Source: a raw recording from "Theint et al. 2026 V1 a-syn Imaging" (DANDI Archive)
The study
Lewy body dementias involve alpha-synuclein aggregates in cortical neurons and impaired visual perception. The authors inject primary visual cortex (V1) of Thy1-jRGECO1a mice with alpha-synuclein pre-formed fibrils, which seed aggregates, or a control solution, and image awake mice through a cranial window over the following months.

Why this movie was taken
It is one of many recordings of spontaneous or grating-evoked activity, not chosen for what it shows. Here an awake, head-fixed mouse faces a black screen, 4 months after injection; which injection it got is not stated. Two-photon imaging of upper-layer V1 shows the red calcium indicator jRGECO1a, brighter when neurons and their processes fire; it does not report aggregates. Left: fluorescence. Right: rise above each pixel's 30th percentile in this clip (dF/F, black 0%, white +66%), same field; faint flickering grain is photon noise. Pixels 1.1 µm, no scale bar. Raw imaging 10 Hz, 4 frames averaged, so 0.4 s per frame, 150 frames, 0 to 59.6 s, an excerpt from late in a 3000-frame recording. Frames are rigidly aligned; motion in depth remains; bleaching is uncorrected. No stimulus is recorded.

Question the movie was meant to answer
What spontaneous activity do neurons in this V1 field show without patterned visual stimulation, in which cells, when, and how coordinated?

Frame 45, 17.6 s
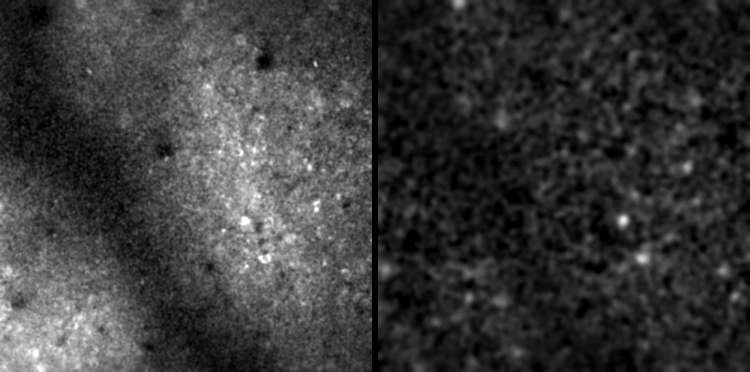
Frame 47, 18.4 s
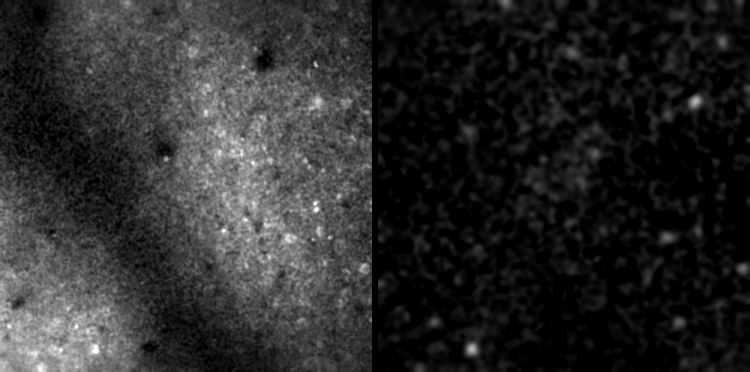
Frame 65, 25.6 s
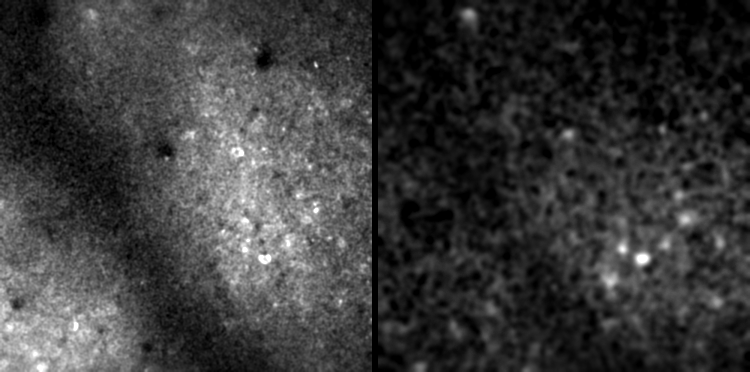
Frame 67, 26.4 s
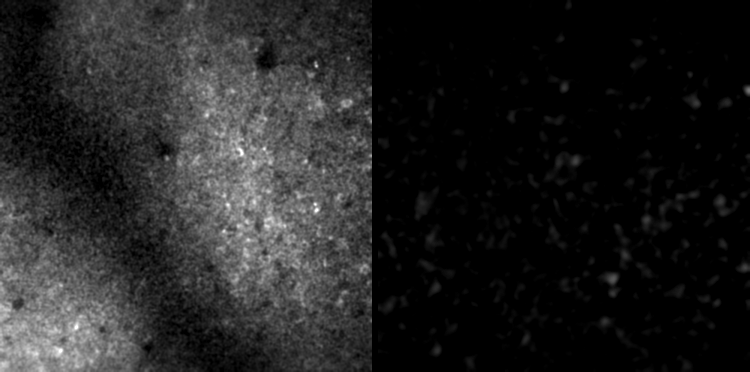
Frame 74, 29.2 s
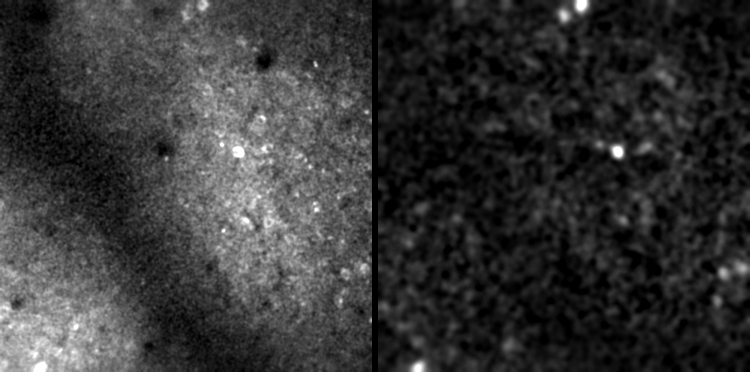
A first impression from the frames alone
One ringed neuron seems to return every 6-11 s from 17.6 s onward. Seen: a soma at the same position, to within my by-eye tolerance, is raised at 17.6, 25.6, 32.0, 40.0, 50.8 and 59.6 s. The notes treat these mostly as separate events. Intervals between the sheet frames are about 8.0, 6.4, 8.0, 10.8 and 8.8 s. I see no clear event there in the sheet frames before 17.6 s. Inference: a loosely regular burster, a cell repeatedly recruited by slow shared drive, or chance in a cell with a higher rate. Six events with frames missing cannot show rhythmicity.

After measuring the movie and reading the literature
A busy visual neuron fires repeatedly; rhythm unproven
One nerve cell in a mouse's visual cortex lit up about ten times in a minute rather than the six first noticed, and with the extra flashes counted its timing is not clearly more regular than chance, although its larger flashes alone are rather evenly spaced.

What could not be tested comes first: only 60 s of a 300 s recording are available, without pupil or running, and the source paper would not open. Ten events cannot settle mild rhythmicity.

Neurons in awake visual cortex fire sparsely without patterned input, and a cell seen lighting up several times can look rhythmic. The first reader saw one ringed soma raised six times from 17.6 to 59.6 s. All six are real and come from one cell: difference images peak within about one pixel of each other and match one footprint far better than quiet frames do. Peaks are 31-55%. Static puncta and a neighbouring dark hole do not change, and shifts are at most 0.3 px, so motion is not the cause.

The list was incomplete. At every 0.4 s the ring also brightens at 1.2, 6.4, 30.0 and 54.8 s, and weakly at 24.0 s; none of the four clear peaks was on the sheet. Three of these five match the footprint only modestly, and a stricter filter drops three. With ten events the coefficient of variation is 0.48 (p=0.076 against random timing with dead time), with eleven 0.55 (p=0.19).

Several results go the other way. The 7-9 larger events alone are more even than chance (p=0.015-0.030, uncorrected). Random trains seen through the reader's frames with small events hidden match the six-event evenness in only 0.8% of simulations, so sampling alone does not explain it. Choice of the most regular-looking cell plausibly supplies the rest: 3 of 40 sites pass the large-event test, about the two expected, and this cell ranks second. Across all five movies 2-5% of sites pass, the chance rate. The processing is a second limit: four-frame averaging merges close events and can lower apparent variability, and the excerpt cuts off the last event.

Coupling to surroundings is better supported but loose. Adjacent neuropil is above its mean at 9 of 10 events and other-soma activity at 10 of 10; both survive regressing out the dark vessel (9 and 9). Yet the correlation falls to 0.17-0.19 with stronger neuropil subtraction, and only 6 of 21 soma-population peaks bring an event. Cause is untested.

Irregular single-cell firing organised at group level is known (PMC4492006), as is graded population coupling (PMC13171287). Conclusion for this one cell: an active, loosely coupled neuron with no demonstrated rhythm, about 72% likely; mild regularity of its larger events, about 18%.

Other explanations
1. Loosely regular burster, at least for larger events (about 18%). For: 7-9 larger events have CV 0.35-0.37, p=0.015-0.030 uncorrected; sampling alone rarely makes CV 0.19. Against: counting the small events gives p=0.076-0.19; it ranks only 2nd of 40 and 3rd of 20 sites at 5 and 6 SD and was chosen post hoc; trace autocorrelation beyond the first lags is at most about 0.2.

2. Periodic slow network drive (about 6%). For: coupling to neuropil and other somata. Against: field and active-soma autocorrelations have no peak above about 0.18; only 6 of 20-21 such population peaks bring a target event; the 50.8 s event comes with neuropil slightly below average.

3. Optical artefact as the cause of the soma events (about 3%). For: the vessel covaries with the trace (r=0.32). Against: sharp ring footprint, hole and puncta unchanged, XY shift at most 0.3 px. It remains a larger risk for the coupling: residual neuropil contamination could explain part of it.

4. Several cells mixed in one ROI (about 1%). Against: major-event centroids within about 1 px. A neighbour active at 1.2 s lies outside the ROI, and may lower that event's footprint match.

5. Fibril-induced abnormality: untestable; injection not stated, aggregates not imaged.

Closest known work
Nearest opened: PMC4492006 (Bellay 2015, passages opened). Same: two-photon imaging of spontaneous pyramidal firing in awake superficial cortex; irregular single-cell firing organised at group level. Differs: rat, other indicator, no alpha-synuclein; it reports CV >1 awake, while this cell's calcium events have CV about 0.5 (0.4 s frames and slow event detection lower CV). What is left as new: nothing established, only one further example cell.

PMC13171287 (passages opened): population coupling forms a continuum from 'soloists' to 'choristers', similar in spontaneous and driven activity; same kind of coupling; differs in macaque V1/V4 and electrodes.

PMC8376248 (passages opened): spontaneous ensembles in awake mouse V1 L2/3; GCaMP6, static blue screen; ensembles, not intervals.

PMC8643497 (passages opened): fibril-seeded mice, awake L2/3 imaging, transients and synchrony; somatosensory cortex; no interval regularity in the passages read.

PMC6974354 (passages opened): V1 L5 transients in darkness; no interval regularity in the passages read.

Abstracts only: PMC7224697, population coupling and plasticity; PMC10781645, ultraslow entorhinal oscillations of tens of seconds to minutes, another area and slower.

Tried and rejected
Rejected: different cells; duplicate frames; XY motion, and depth motion as judged by static puncta, hole and frame similarity; periodic population drive by autocorrelation; an excess of regular cells in five movies; event list depending on neuropil coefficient. 

Withdrawn: that incomplete sampling alone explains the rhythm (simulation gives CV <=0.19 in 0.8%). 

Not claimed: partner cells; best of about 140 correlations 0.37 against a shift-null 95th percentile for the maximum of 0.36. 

Not possible: full 3000-frame trace, pupil, running, paper text.

